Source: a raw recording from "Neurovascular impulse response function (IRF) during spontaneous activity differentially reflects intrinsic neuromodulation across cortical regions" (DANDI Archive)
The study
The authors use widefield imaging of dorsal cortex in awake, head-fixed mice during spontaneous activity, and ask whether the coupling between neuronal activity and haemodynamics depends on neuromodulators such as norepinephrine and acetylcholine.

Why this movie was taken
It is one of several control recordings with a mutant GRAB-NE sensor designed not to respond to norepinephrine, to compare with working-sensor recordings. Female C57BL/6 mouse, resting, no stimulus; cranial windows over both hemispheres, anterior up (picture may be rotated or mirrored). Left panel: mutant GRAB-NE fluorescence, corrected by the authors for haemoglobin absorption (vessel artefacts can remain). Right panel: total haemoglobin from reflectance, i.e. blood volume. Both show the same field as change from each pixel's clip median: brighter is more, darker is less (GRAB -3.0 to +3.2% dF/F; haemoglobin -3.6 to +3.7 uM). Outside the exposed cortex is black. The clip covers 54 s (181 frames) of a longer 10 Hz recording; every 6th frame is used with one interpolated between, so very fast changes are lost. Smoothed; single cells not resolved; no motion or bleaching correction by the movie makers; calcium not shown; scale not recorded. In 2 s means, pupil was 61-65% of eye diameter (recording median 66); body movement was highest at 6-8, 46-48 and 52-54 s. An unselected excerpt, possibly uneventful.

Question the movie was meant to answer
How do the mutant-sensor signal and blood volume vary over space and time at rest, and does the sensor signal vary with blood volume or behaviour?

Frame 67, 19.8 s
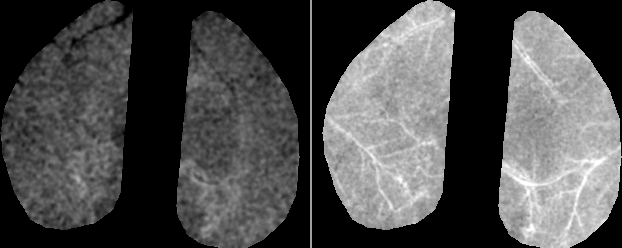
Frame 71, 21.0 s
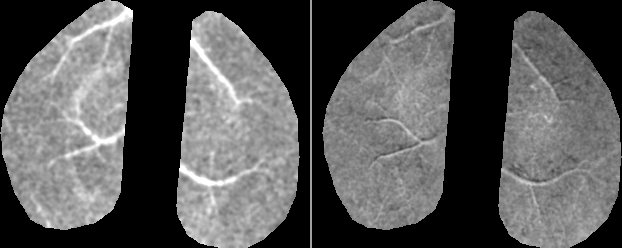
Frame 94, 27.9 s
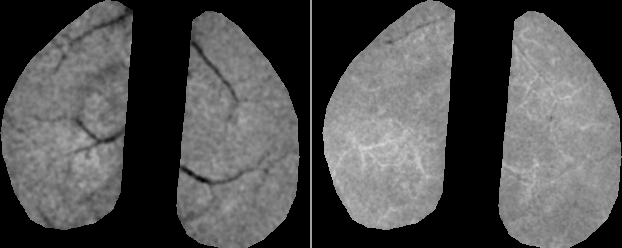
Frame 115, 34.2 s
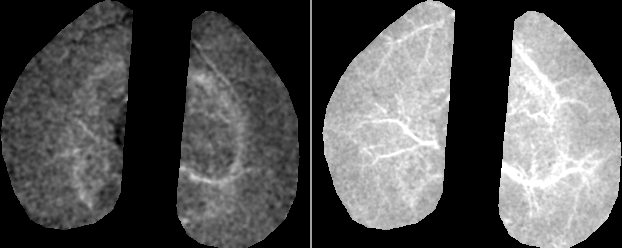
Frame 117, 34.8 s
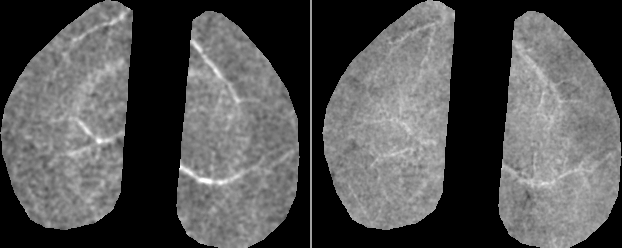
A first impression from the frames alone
The mutant-sensor arc may trace the watershed between cerebral artery territories and its tortuous pial collaterals. Seen: the arc is a thin curved band, not a filled medial zone. At 26.1 s the bright sensor arc lies about where winding vessels have filled with blood, and at 34.2 s it traces a near-complete oval through the same place. It returns there with dark sign at 1.5, 12.6 and 13.8 s. Established: tortuous pial collaterals join middle and anterior cerebral branches along a curved watershed in mouse cortex. Inference: vessel architecture or oxygenation at the watershed could make a uniform haemoglobin correction fail along this line. The notes call it a regional error but give no anatomical reason for its shape. If right, arc-shaped 'transmitter' patterns in other widefield data could be vascular territory borders.

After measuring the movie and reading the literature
Mutant-sensor arc tracks blood, not artery links
A curved band in a norepinephrine-blind control sensor is real and stays in place, but it rises and falls with local blood volume and is no closer to visible vessels than chance, so it is most likely an imperfect blood correction at a border whose nature remains unidentified.

Limits first: without angiography, an atlas, raw reflectance or uncorrected fluorescence, the anatomical cause of the arc cannot be tested directly here.

The left panel shows a sensor that should not report norepinephrine, yet a curved medial band brightens and darkens in it. The first reader proposed that it marks the watershed between cerebral artery territories.

The band is real. It is about 12 px wide, reaches about +1% dF/F at frames 114-115 and -0.9% at frame 43, and is weak at frame 88, one of the key frames cited. With vessels masked, a prominent ridge is present in 5 of 6 mutant-sensor hemispheres from 3 mice, and in 0 of 3 working-sensor hemispheres from 2 mice. Those differ in genotype and indicators, so this is not a clean control. In two recordings of one mouse the separately traced arcs agree within about 1 px.

It follows blood. In those 5 hemispheres arc contrast tracks local blood volume at r=0.88-0.98, in real frames alone and in both clip halves, at zero lag. Because ridges were selected by their relation to blood, the cleaner test is a ridge traced in one recording and applied to another: r=0.975. Control curves can also correlate strongly, mostly with opposite sign near the arc and with smaller contrast, so correlation alone is not proof. Positive sign in an already corrected signal suggests over-correction, as a fixed-pathlength method would give where local optics differ. That mechanism is inferred.

It does not follow visible vessels. None of the 5 prominent hemispheres is closer to vessels than displaced copies of its own arc (P=0.19-0.93). At frame 88 the apparent match was partly the winding vessel itself showing in the sensor panel. Against my reading, a belt where blood dynamics change lies near the arc in 2 of 4 tested hemispheres, but farther away or unclear in the other two. A hidden territory border is weakened, not excluded.

The border's nature is open. Lobes with cusps at large veins, variation between mice and a one-sided arc in 716 fit a feature of the preparation, such as tissue spreading from the retained midline bone. Partial mirror symmetry (r 0.52-0.67) fits anatomy instead. Blood-volume amplitude peaks at the rim in two of three mice only.

That sensor fluorescence can carry uneven haemodynamic signal is known (PMC12119086). What remains new is a description of a rim-shaped residual in three mice, in clips excerpted from processed maps; the source paper could not be found or read.

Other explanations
1. Watershed with tortuous collaterals (about 8%). Test needed: distance to vessels against chance. Result: of 5 prominent hemispheres in 3 mice (7 hemisphere-recordings) none is closer to vessels than shifted or mirrored copies of its own arc (P=0.19-0.67 and 0.93). For: a short stretch of contact in B6_251 right (distance 4.9 against null 5.8 px, P=0.19); in 716 right the best curve is near vessels (P=0.04, uncorrected) but has no real arc (prominence 0.15); a belt of HbT dissimilarity lies near it in B6_251 right (723 peak 5-15 px lateral to the arc, 722 peak 0-5 px) and 716 left (peak about -5 px). It is 20 px or more lateral, or unclear, in B6_251 left and 721 left. The vessel test uses all visible vessels, not identified arteries, so it refutes a visible collateral line more firmly than an unseen territory border.
2. Cortical-area or expression border (about 20%). For: medial and roughly bilateral. Against: vein cusps, median lateral position 0.29-0.50 of hemisphere width, one-sided in 716. Not excluded.
3. Lateral motion (below 5%): opposing borders share one sign; movement r=0.09. Vertical motion or defocus is untested.
4. Norepinephrine (below 3%): mutant sensor and zero-lag HbT coupling.
5. Projection, averaging or excerpting: the arc is in single frames, in real frames only and in both halves, and in a second excerpt, so interpolation or clip choice did not make it. Median subtraction cannot create a time-varying band. The authors' own correction could, and that is the favoured cause.

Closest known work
Nearest: PMC12119086 (opened): widefield GFP and GRAB-NE1m signals are largely explained by haemodynamic occlusion, and occlusion effects differ by region and depth. Same: sensor signal without transmitter content, spatially uneven. Differs: no curved rim and no mutant GRAB-NE in the passages read.
PMC11177117 (opened): same kind of split-window preparation and fixed-pathlength correction; uneven brightness stated; no arc residual in the passages read.
PMC3295810 (opened): ACA-MCA pial collaterals in mice; background to the first reader's idea only.
PMC4922613 (abstract only): local and global haemodynamic components in visual cortex.
Left as new: only the description of a sharp rim-shaped residual in these mutant recordings, not a new biological effect.

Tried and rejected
Maps from naive frame halves were offset by about 11 px between panels; not used for vessel comparison. A first vessel test favoured the watershed (vessel ridge strength 3.2 on the arc against 1.0-1.9 beside it), but the ridge came from a map still containing vessels; with vessels masked the match was at chance. The 0.98 correlation alone was rejected as proof because control curves can also correlate strongly. Pixel noise as a brightness proxy was inconclusive. One similarity test in 721 failed on off-mask points. Searches for window regrowth returned mainly clinical or window-method papers, not opened.

